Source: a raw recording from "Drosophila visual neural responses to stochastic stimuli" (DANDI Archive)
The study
The authors image neurons of the motion-detection circuit in the optic lobe of living fruit flies during visual stimulation, and change ion channel expression in single cell types to ask how the timing of inputs to the direction-selective T4 and T5 cells bears on speed tuning.

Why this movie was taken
It is one of many recordings in the collection, from a female control fly with no manipulation listed (Mi1_GC6f); other flies carry RNAi in Mi1. Mi1 neurons, excitatory medulla inputs to T4, express GCaMP6f (brighter when calcium rises). Two-photon imaging, 930 nm excitation, one fluorescence panel. The clip is an excerpt, 0 to 59.69 s, 195 frames, each averaging 4 raw frames (about 0.31 s per frame, taking the stated 13 Hz; the file's series header says 3 Hz, taken to be an error), so faster changes are blurred. Scale not recorded; the picture may be rotated or mirrored. What was shown to the fly during this clip is not stored. The stored frames appear already motion-corrected: black margins and jumps can come from this, and 12 raw frames were moved back. Horizontal stripes or uniform background flicker are probably stray stimulus light. Light smoothing, fixed contrast; no bleaching correction. Nobody chose the clip for what it shows; it may be uneventful.

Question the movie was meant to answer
Does the calcium signal of unmanipulated Mi1 neurons change during a visual stimulation session, and if so where and with what time course?

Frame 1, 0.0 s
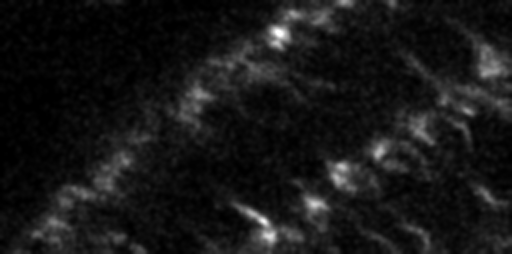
Mi1 neurons are columnar cells of the medulla, one per visual column, so the population forms a retinotopic map. In other work, light increments relieve glutamatergic inhibition from lamina L1 cells, with GABAergic inhibition in the circuit also contributing (PMC6845231); Mi1 then depolarizes, calcium enters, and it excites T4 dendrites through acetylcholine. T4 compares this input with differently timed inputs from neighbouring columns to extract the direction of bright-edge motion, so Mi1's response kinetics matter for speed tuning. This control fly carries no listed manipulation, so the recording asks how GCaMP6f fluorescence, and thus calcium, behaves in normal Mi1 during a session whose stimulus is unknown.

The arbors lie in layers: one nearly continuous, textured band and, parallel to it, a row of separate clumps, probably arbors of neighbouring columns, with thin neurites running beyond them. Mi1 has dendrites in M1 and M5 and sends its axon to M9/10 (PMC5991427); the band beyond which little labelling appears is perhaps M9/10 and the clumps M5, but orientation is unrecorded, so this is a guess. I call the clumps terminals for short, though in M5 they would be largely the arbors that receive L1 input.

At this moment the terminals differ in brightness, with a few clumps and one neurite segment strongest. A single frame cannot separate higher calcium from more indicator or better focus, so I treat this as the starting level, not a response.

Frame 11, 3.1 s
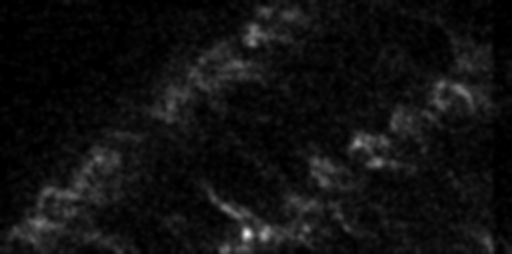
Mi1 terminals may have raised their calcium briefly here, but tissue movement prevents a firm reading. Between about 1.5 and 2.5 s the nearly continuous arbor layer brightens along much of its length, and two neighbouring clumps in the parallel row brighten with it, one strongly. The next clumps along that row are instead weaker than at 0.9 s. Stray light or a gain change would not push neighbouring columns in opposite directions. Column-by-column calcium entry could, if each Mi1 follows light in its own small patch of visual space, but so could a slight tilt of the brain, and the clumps also change outline.

By 3.1 s both layers are dimmer and displaced, the strongest clump is barely recognizable, and other arbor profiles appear. GCaMP6f decay alone would dim the same arbors without reshaping them, so the brain probably moved partly out of the focal plane. This drop therefore does not show Mi1 calcium falling.

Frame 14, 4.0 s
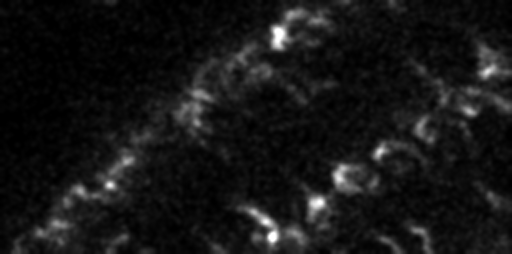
The medulla most likely stopped moving and came to rest in a plane that cuts well-labelled Mi1 arbors, so most of this brightening reports tissue position rather than calcium. Both layers are smeared and faint at 3.4 s, as if the brain were still moving while the raw frames were averaged. By 3.7 s the arbors are sharp but differently shaped, with several clumps now C- or ring-like. Mi1 processes perhaps wrap around unlabelled neurites of other cells in the same column. This supports the earlier reading that the dimming was displacement.

From 3.7 to 4.0 s the same profiles stay in place and brighten together in both layers and in the thin neurites, while the background stays dark. A shared calcium rise, for instance to a wide light increment, would do this. So would the last of the focal drift, which I favour because the rise directly follows the movement and outlines also sharpen. If brightness now changes with shapes fixed, calcium becomes the better explanation.

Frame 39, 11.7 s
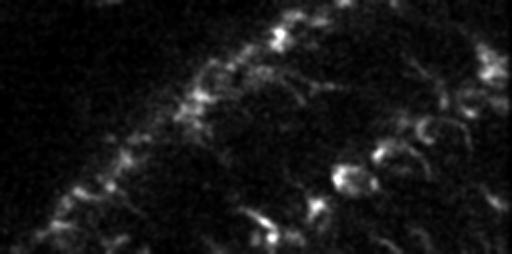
Mi1 calcium may dip and recover across many columns near 7.1 s, although the arbors end this interval close to where they began. At 7.1 s the terminals, the oblique neurite and the continuous layer are all weak together, about 30% below their usual level, with outlines kept; by 7.4 s most are a third or more brighter. A brief fall in shared drive, such as a darker stimulus phase that lets L1 inhibit these cells, fits GCaMP6f kinetics. The tissue shifts by only about a twentieth of a column spacing during the recovery, but a small change of depth, or of excitation, would also dim both layers alike.

Shortly before, neighbours differ: from 6.2 to 6.5 s the star-shaped terminal loses about a quarter of its brightness while the ring, the arc and the next terminal gain about a fifth, in fixed positions. Mi1 cells seeing different patches of visual space could do this, although a slight tilt remains possible.

Near 8.3 s the ring and the terminals further along the row brighten and fade again by 8.6 s. At 9.2 s the medulla slips: the ring and star-shaped terminals dim and shift while a terminal further along shows a fuller arc, so this dip is displacement. The arbors are back in place by 9.5 s and bright by 10.2 s. Without the stimulus record none of these changes can be called a visual response.

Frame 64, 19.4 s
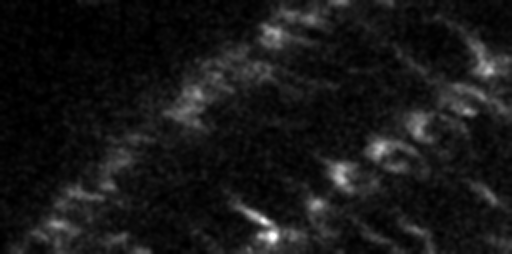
Mi1 columns weaken unevenly near 15.4 s, a less convincing calcium candidate than the shared dip at 7.1 s. After a small slip at 12.6 s, the star-shaped terminal is bright until 14.8 s. From 14.5 to 15.4 s it loses more than a third of its brightness, and the ring, the arc and the terminal beyond lose about a quarter, with parts of the continuous layer. The oblique neurite keeps its brightness, which argues against a uniform gain change, but some outlines soften. A fall in drive from L1-relieved input could dim these cells within GCaMP6f's kinetics, and so could a small shift in depth.

The recovery is not shared. The star-shaped terminal is bright again by 16.0 s, while the ring and arc brighten only across another slip at 16.3 s, reaching their peak at 16.9 s. Their return therefore largely reports tissue position.

From 17.5 to 18.8 s the star-shaped terminal fades by about half while the arc-shaped terminal two columns along falls much less, a difference local input could produce, though focus could too. At 19.1 s the medulla slips once more, and at 19.4 s both layers are blurred and the ring is an open clump, so the still weaker star-shaped terminal is most likely displaced rather than low in calcium.

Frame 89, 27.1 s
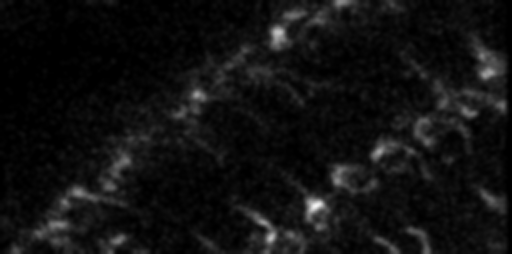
The medulla slips twice here, and most differences between Mi1 columns follow those movements rather than calcium. Before the first, at 20.6 s, the terminals, the oblique neurite and the continuous layer all fall by about a quarter within 0.3 s while keeping place and outline. A shared fall in drive could do this, but the tissue starts to move only half a second later, so this may be the beginning of the slip. By 21.8 s the arbors are displaced by about a third of a column spacing, blurred and reshaped; the ring, star-shaped and arc-shaped terminals are back by 22.5 s.

From 23.7 to 24.6 s the ring brightens by nearly a half, and the middle of the continuous layer by about a third, while the star-shaped terminal stays level. Calcium entry in some columns could do this, and the ring fades again by 24.9 s, fast enough for GCaMP6f; the arc brightens less, and a small shift accompanies the change.

At 25.2 to 25.5 s a second slip recuts the row: the ring thins while the arc becomes a fuller loop. The ring's weakness beside a bright star-shaped terminal at 25.8 s therefore cannot be separated from this movement, and it recovers by 26.2 s. By 27.1 s most arbors are about a fifth weaker than usual although in place; the star-shaped terminal is not.

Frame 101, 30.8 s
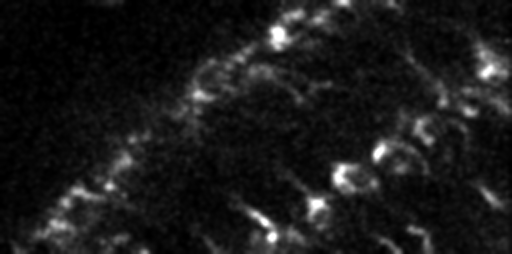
Mi1 calcium may rise across many columns twice in quick succession, near 27.7 and 28.6 s. The ring-like terminal about doubles in brightness from 27.1 to 27.7 s without changing its outline, and the star-shaped, arc-shaped and next terminals, the oblique neurite and much of the continuous layer gain roughly a third to three quarters. By 28.3 s they have lost about 10 to 30% of their peak, then most rise again at 28.6 s, all with very little movement. Shared excitatory drive repeated after about 0.9 s, perhaps from wide light increments, could do this at a pace GCaMP6f can follow. The unequal gains, largest in the ring, speak against a simple change of excitation, but a terminal further along the row briefly closes into a loop and fine layer processes differ, so depth may contribute.

From 29.2 to 30.2 s the brain moves: the ring becomes a fan of strands and the star-shaped terminal almost disappears. The arbors are back in place at 30.5 s, still soft. At 30.8 s the row brightens by a further fifth to two fifths, the continuous layer much less in most places, and outlines sharpen. Settling tissue explains at least part of this last rise, with any calcium entry hidden inside it.

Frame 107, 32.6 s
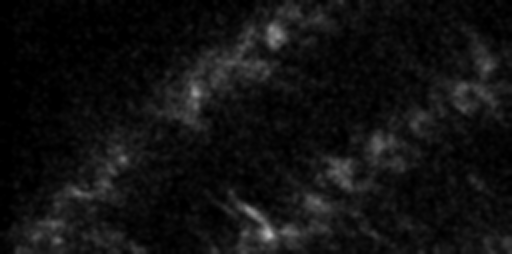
Mi1 calcium may decline in some columns after 30.8 s while a neighbour stays nearly steady, before another brain movement hides the signal. Until 32.0 s most terminals keep their places. The arc-shaped terminal loses about a third of its brightness within 0.3 s and a further quarter by 32.0 s, and the next terminal along the row weakens with it, at a pace GCaMP6f decay allows. The star-shaped terminal stays bright, the ring between them dims by 31.7 s but partly recovers at 32.0 s, and the middle of the continuous layer strengthens briefly at 31.1 s. Local visual input to each column could do this. However, the loss grows in one direction along the row, as a slight tilt would produce, and the arc's thin rim is still clear at 31.4 s while its bright end is already weaker, so I cannot separate the two.

The fast drop from 32.3 to 32.6 s is most likely displacement: both layers blur and the ring loses its outline. The oblique neurite stays sharp, perhaps because it extends through depth, so it changes less when the plane shifts.

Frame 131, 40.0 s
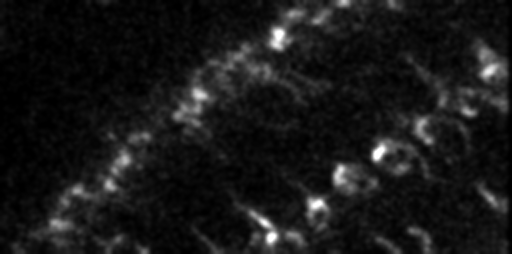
Individual Mi1 columns may change calcium separately between two further slips, with no lasting change across the population. The movement continues to 32.9 s, and the medulla is back in plane by 33.2 s, confirming that the loss at 32.6 s was displacement. From 33.2 to 33.5 s the ring-like terminal brightens by about a half while its neighbours change little, then loses about half of that peak by 34.5 s in a nearly fixed place; the star-shaped and arc-shaped terminals lose much less, and the oblique neurite none. Brief calcium entry in one column, followed by GCaMP6f decay, could do this. A shared light or gain change could not, although the late part of the fall runs into the next slip.

That slip peaks at 35.1 to 35.4 s: terminals are recut and a thin neurite, probably an Mi1 process linking the layers, appears beside the star-shaped terminal. The view returns by 35.7 s.

From 36.6 to 37.8 s the star-shaped terminal is weak while the ring and arc are strong. It then brightens by more than half by 38.5 s with those two nearly unchanged. Local input could differ this way, but a small sideways shift accompanies it, as a tilt would. The dimming at 38.8 to 39.4 s includes another slip, and both layers are in place and bright by 40.0 s. The brain probably moves with the fly's body and then settles.

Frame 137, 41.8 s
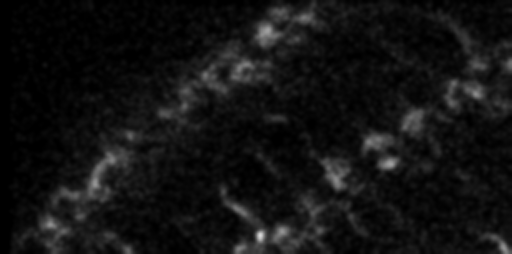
Mi1 calcium shows no clear lasting change here before the brain slips out of plane again. Until 40.9 s most terminals stay in place. The ring-like terminal and the middle of the continuous layer strengthen slightly at 40.9 s while the star-shaped terminal weakens, as cells viewing different patches might do. These differences are no larger than the fluctuations from one frame to the next, so I do not count them as responses.

Both layers and the oblique neurite begin to dim at 41.2 s. By 41.8 s the arbors have shifted and been recut: the arc-shaped terminal splits into two pieces, the ring becomes a compact clump, and fine branches appear near where the star-shaped terminal was. GCaMP6f decay would not do this, so body movement probably displaced the medulla. The next terminal along the row changes from an open C to a filled clump, suggesting that Mi1 terminals are hollow at some depths and solid at others, perhaps partly enclosing unlabelled neurites.

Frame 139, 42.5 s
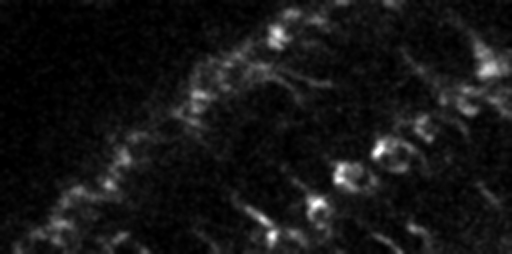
The medulla most likely moves back toward its resting plane here, so the brightening of Mi1 terminals mainly reports position, with any calcium rise hidden inside it. Three neighbouring terminals open in step: they are mostly clumps or fragments at 41.8 s, partial cups and arcs by 42.2 s, and bright-walled rings or near-rings by 42.5 s. Calcium entry would brighten existing profiles, but would not reshape several columns together within 0.6 s while a short neurite segment between the layers disappears.

This strengthens the idea that Mi1 terminals are hollow at some depths. The walls are brightest mainly on the side facing the continuous layer, perhaps where more Mi1 membrane lies in the plane, though local calcium could add to it. Fine processes now leave the continuous layer toward the terminal row; they are probably Mi1 neurites linking the two layers. The layer itself changes texture and brightens only in patches, unlike a uniform gain change.

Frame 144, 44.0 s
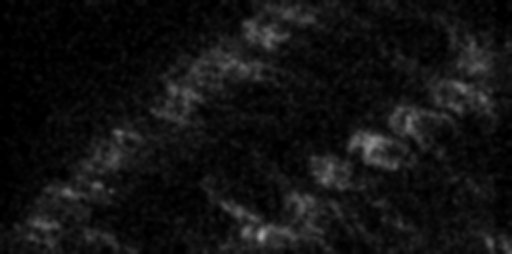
Neighbouring Mi1 columns may differ briefly in calcium here, before the medulla moves again. Until 43.7 s the terminals keep nearly the same places. The star-shaped terminal strengthens from 42.8 s and is still bright at 43.7 s, while the adjacent ring, whose wall had already weakened by 42.8 s, recovers partly and then fades. A shared light or gain change would not separate neighbours like this; different visual input to each column could. However, the star-shaped terminal's hollow part closes as its upper part fills in at 43.4 s and shows again at 43.7 s, and the ring's wall changes too, so a small focal shift is at least as likely.

The fall from 43.7 to 44.0 s is most likely displacement, not calcium decay: both layers blur, the star-shaped terminal nearly vanishes, and the arc becomes a broad patch. The oblique neurite, still sharp during the 32.6 s slip, now smears as well, suggesting a larger movement or more motion during averaging.

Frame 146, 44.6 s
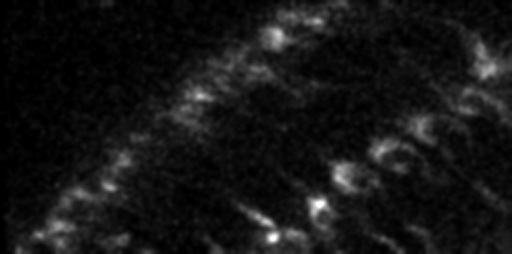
The medulla most likely returns to its resting plane here, so the brightening of the Mi1 terminals again mainly reports position. At 44.3 s the ring-like terminal is a compact clump and the arc-shaped terminal is in two pieces, much as at 41.8 s. By 44.6 s both have reopened into hollow profiles, and the star-shaped terminal has regained its bright head and hollow part. Similar intermediate shapes in two separate slips suggest that the brain moves through similar depths each time, and that these shapes are fixed Mi1 anatomy rather than activity.

The ring's brightest part moves from its far side at 44.3 s to the wall facing the continuous layer at 44.6 s, as a new section through the terminal would produce. The star-shaped terminal ends brightest in the row, so extra calcium there is possible, but its reshaping hides any such rise. The oblique neurite and thin processes beyond the terminals sharpen too, consistent with the tissue settling.

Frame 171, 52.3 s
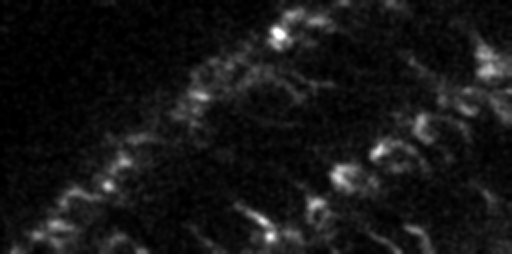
One Mi1 column probably raises its calcium alone at 45.8 s, the clearest local candidate so far. Between 45.5 and 45.8 s the ring-like terminal brightens by a half to two thirds on all sides, with its outline and place kept, while the star-shaped terminal, the arc and the next terminal change by no more than about a tenth. It fades by about a sixth by 46.2 s and stays bright at 46.5 s. A gain change or wide light increment would affect the neighbours, and a tilt should change the terminals on either side in opposite ways. Calcium entry in a single column, perhaps driven by its own patch of visual space, fits better and is within GCaMP6f kinetics. The missing stimulus record leaves its cause unknown, and a very local change of depth is not fully excluded.

The medulla then slips at 46.8, 48.6 and 50.2 s. Each time terminals dim or are recut, the star-shaped one most, and the familiar view returns within about 0.3 to 0.6 s. The arc's higher brightness at 47.1 s follows the first of these slips, so it need not be calcium.

Soon after the third slip, from 50.8 to 51.1 s, the ring, arc and next terminal brighten by roughly a seventh to a quarter in nearly fixed shapes, then the arc and next terminal fade by 51.4 s and the ring more slowly. A brief shared rise is possible, but the oblique neurite does not join it and tissue may still be settling. The population shows no lasting change.

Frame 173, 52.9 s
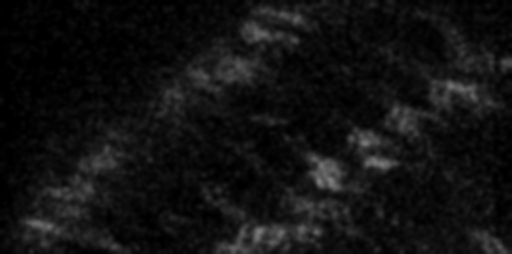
The medulla most likely slips out of plane again, so the dimming of the Mi1 terminals does not show calcium falling. The profiles are still in place at 52.3 s, so the movement develops within about 0.6 s. At 52.6 s the ring-like terminal keeps its bright wall facing the continuous layer, while the arc's bright end fades and broadens and a compact spot strengthens in its lower part. GCaMP6f decay could dim the arc's end but would not redistribute its profile this way.

By 52.9 s both layers blur and have moved by about a third of a column spacing, the oblique neurite is no longer recognizable, and the star-shaped terminal dissolves into faint texture. The ring is a compact clump and the arc two pieces, much as at 41.8 and 44.3 s. This repeat supports fixed Mi1 anatomy sampled at similar depths, perhaps because the same body or head muscles push the brain each time.

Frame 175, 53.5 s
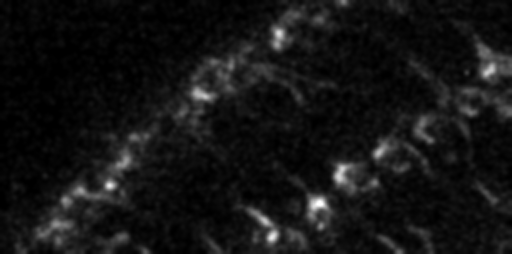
The medulla most likely settles back into its resting plane, so the brightening of the Mi1 terminals again mainly reports position. The arbors reopen in stages. At 53.2 s the ring-like terminal is half open, the arc is a cup above a separate lower strip, and the star-shaped terminal is only a compact patch. By 53.5 s the ring and star-shaped terminal are hollow again, and the ring's wall facing the continuous layer is bright. Calcium entry would not reshape neighbouring columns in this order.

The oblique neurite is already sharp at 53.2 s, before the terminals finish reopening, which supports the idea that it extends through depth.

The star-shaped terminal ends brightest in the row, as it did after the slip at 44.6 s, though it was dim at 52.3 s. Slightly different resting depths could explain this, or a calcium rise linked to the fly's movement or to the stimulus. Its reshaping prevents a choice.

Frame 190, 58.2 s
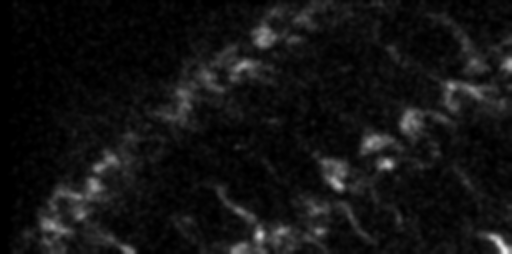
Mi1 terminals may differ in calcium between two brain slips, but there is still no shared, lasting change. From 53.5 to 55.1 s most profiles stay in place; the arc-shaped terminal is weak and its bright end fades slightly while a clump in the continuous layer brightens. At 55.4 s the ring-like terminal brightens by nearly a half within 0.3 s, with its outline kept, while the adjacent arc does not change and the star-shaped terminal gains about a fifth. This resembles the ring's lone rise at 45.8 s, and calcium entry in one or two columns could do it. The next slip begins within 0.3 s, so its decay cannot be followed and depth may contribute.

At 56.0 s the medulla slips: terminals dim and are recut, and a thin neurite appears beside the star-shaped terminal, as at 35.1 s. By 56.6 s the arc's end is bright again, but the star-shaped terminal stays weak and small through 57.2 s, as does part of the continuous layer. Lower calcium or a slightly different resting depth could explain this. Since this terminal does not brighten after every slip, a consistent movement-linked calcium rise, suggested at 53.5 s, now looks less likely.

By 58.2 s another slip leaves the ring a compact clump and the arc in two pieces, the recurring anatomical section rather than calcium decay.

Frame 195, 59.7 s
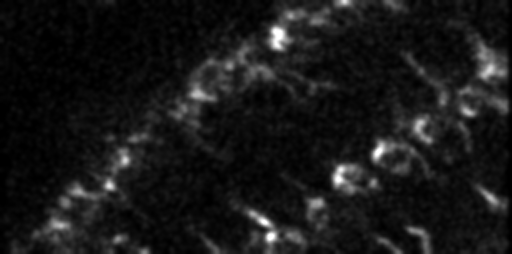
The medulla most likely returns to its resting plane, so most of the Mi1 brightening again reports position. The ring-like and arc-shaped terminals reopen while still blurred at 58.5 s and are sharp by 58.8 s, and the thin neurites beyond the row are recut with them. The star-shaped terminal recovers more slowly, regaining a hollow profile by 59.4 s but staying small, so it again does not brighten strongly after a slip.

From 59.4 to 59.7 s the ring, the oblique neurite and several clumps in the continuous layer brighten with mostly fixed outlines. A shared calcium rise could do this, but the next terminal's wide arc breaks up, so focus may contribute, and the clip ends before any decay could be seen.

Over the minute, Mi1 calcium shows no lasting population-wide change. Brief shared or column-specific changes remain possible, but repeated brain movement and the missing stimulus record prevent identifying any as a visual response.

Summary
Mi1 neurons carry light-increment signals through each medulla column to T4. In other work, light relieves inhibition that depends on L1 glutamate and also on GABA (PMC6845231), Mi1 depolarizes, and calcium enters, which GCaMP6f reports. Here the Mi1 arbors form a continuous layer, perhaps M9/10, and a parallel row of columnar arbors, called terminals here, perhaps M5, linked by thin neurites.

The clearest process was repeated movement of the medulla through the focal plane: about twenty slips, near 0.3, 3.1, 9.2, 12.6, 16.3, 19.1, 21.8, 25.2, 30.2, 32.9, 35.4, 39.1, 41.8, 44.0, 46.8, 48.6, 50.2, 52.9, 56.0 and 58.2 s. They recurred every 1.5 to 5.8 s, about 2.8 s in the median. The larger ones recut the arbors, and familiar profiles usually returned within a second, so many of the large brightness changes report position.

Between slips, Mi1 calcium may have dipped across many columns at 7.1 s and risen across them near 27.7 and 28.6 s. One column, the ring-like terminal, brightened almost alone at 33.5 and 45.8 s, and with a weaker rise in the star-shaped terminal at 55.4 s. At 59.7 s most terminals are as bright as at 0.0 s or brighter, with sharper walls, but the star-shaped terminal is weaker.

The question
The movie answers partly. Mi1 fluorescence certainly changes, in both layers, but many of the largest changes are displacement: at 41.8 s the ring-like terminal is a clump and the arc is in two pieces, whereas at 40.9 and 52.3 s both are hollow. With outlines kept, the shared dip at 7.1 s was about 30% and the ring about doubled by 27.7 s, each change lasting a second or less; the ring's lone rise at 45.8 s was about a half to two thirds within 0.3 s. These are the best calcium candidates, though a small change of depth could still mimic them. The star-shaped and arc-shaped terminals often changed in opposite ways, but this partly followed small shifts of the tissue. There was no lasting population-wide fall. Without the stimulus record, no change can be called a visual response or given a reliable time course, and 0.31 s averaging hides faster kinetics.

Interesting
1. Mi1 terminals are hollow at some depths and solid at others (40.9, 59.7 versus 41.8 s). They may partly enclose unlabelled neurites of the same column. In the developing medulla, Mi1 growth cones surround those of the photoreceptors R7 and R8 (PMC12346307), but in this adult the wrapping is a guess. I am fairly sure of the shape. High-resolution stacks with a second label, or connectome reconstructions, would test it.

2. The medulla moves the same way in every slip and passes through similar sections: the ring becomes a clump and the arc two pieces near 41.8, 44.3, 52.9 and 58.2 s. The same body or head muscles may push the brain each time. The repetition is clear, the cause a guess. Filming the legs, proboscis and abdomen during imaging would test it.

3. The ring brightened at 45.8 s while its neighbours hardly changed and the tissue stayed still, perhaps because one column saw its own patch of visual space. My confidence is moderate that this was calcium and low that it was visual. A calcium-insensitive red marker in Mi1, volumetric imaging and receptive-field mapping with a logged stimulus would test it.

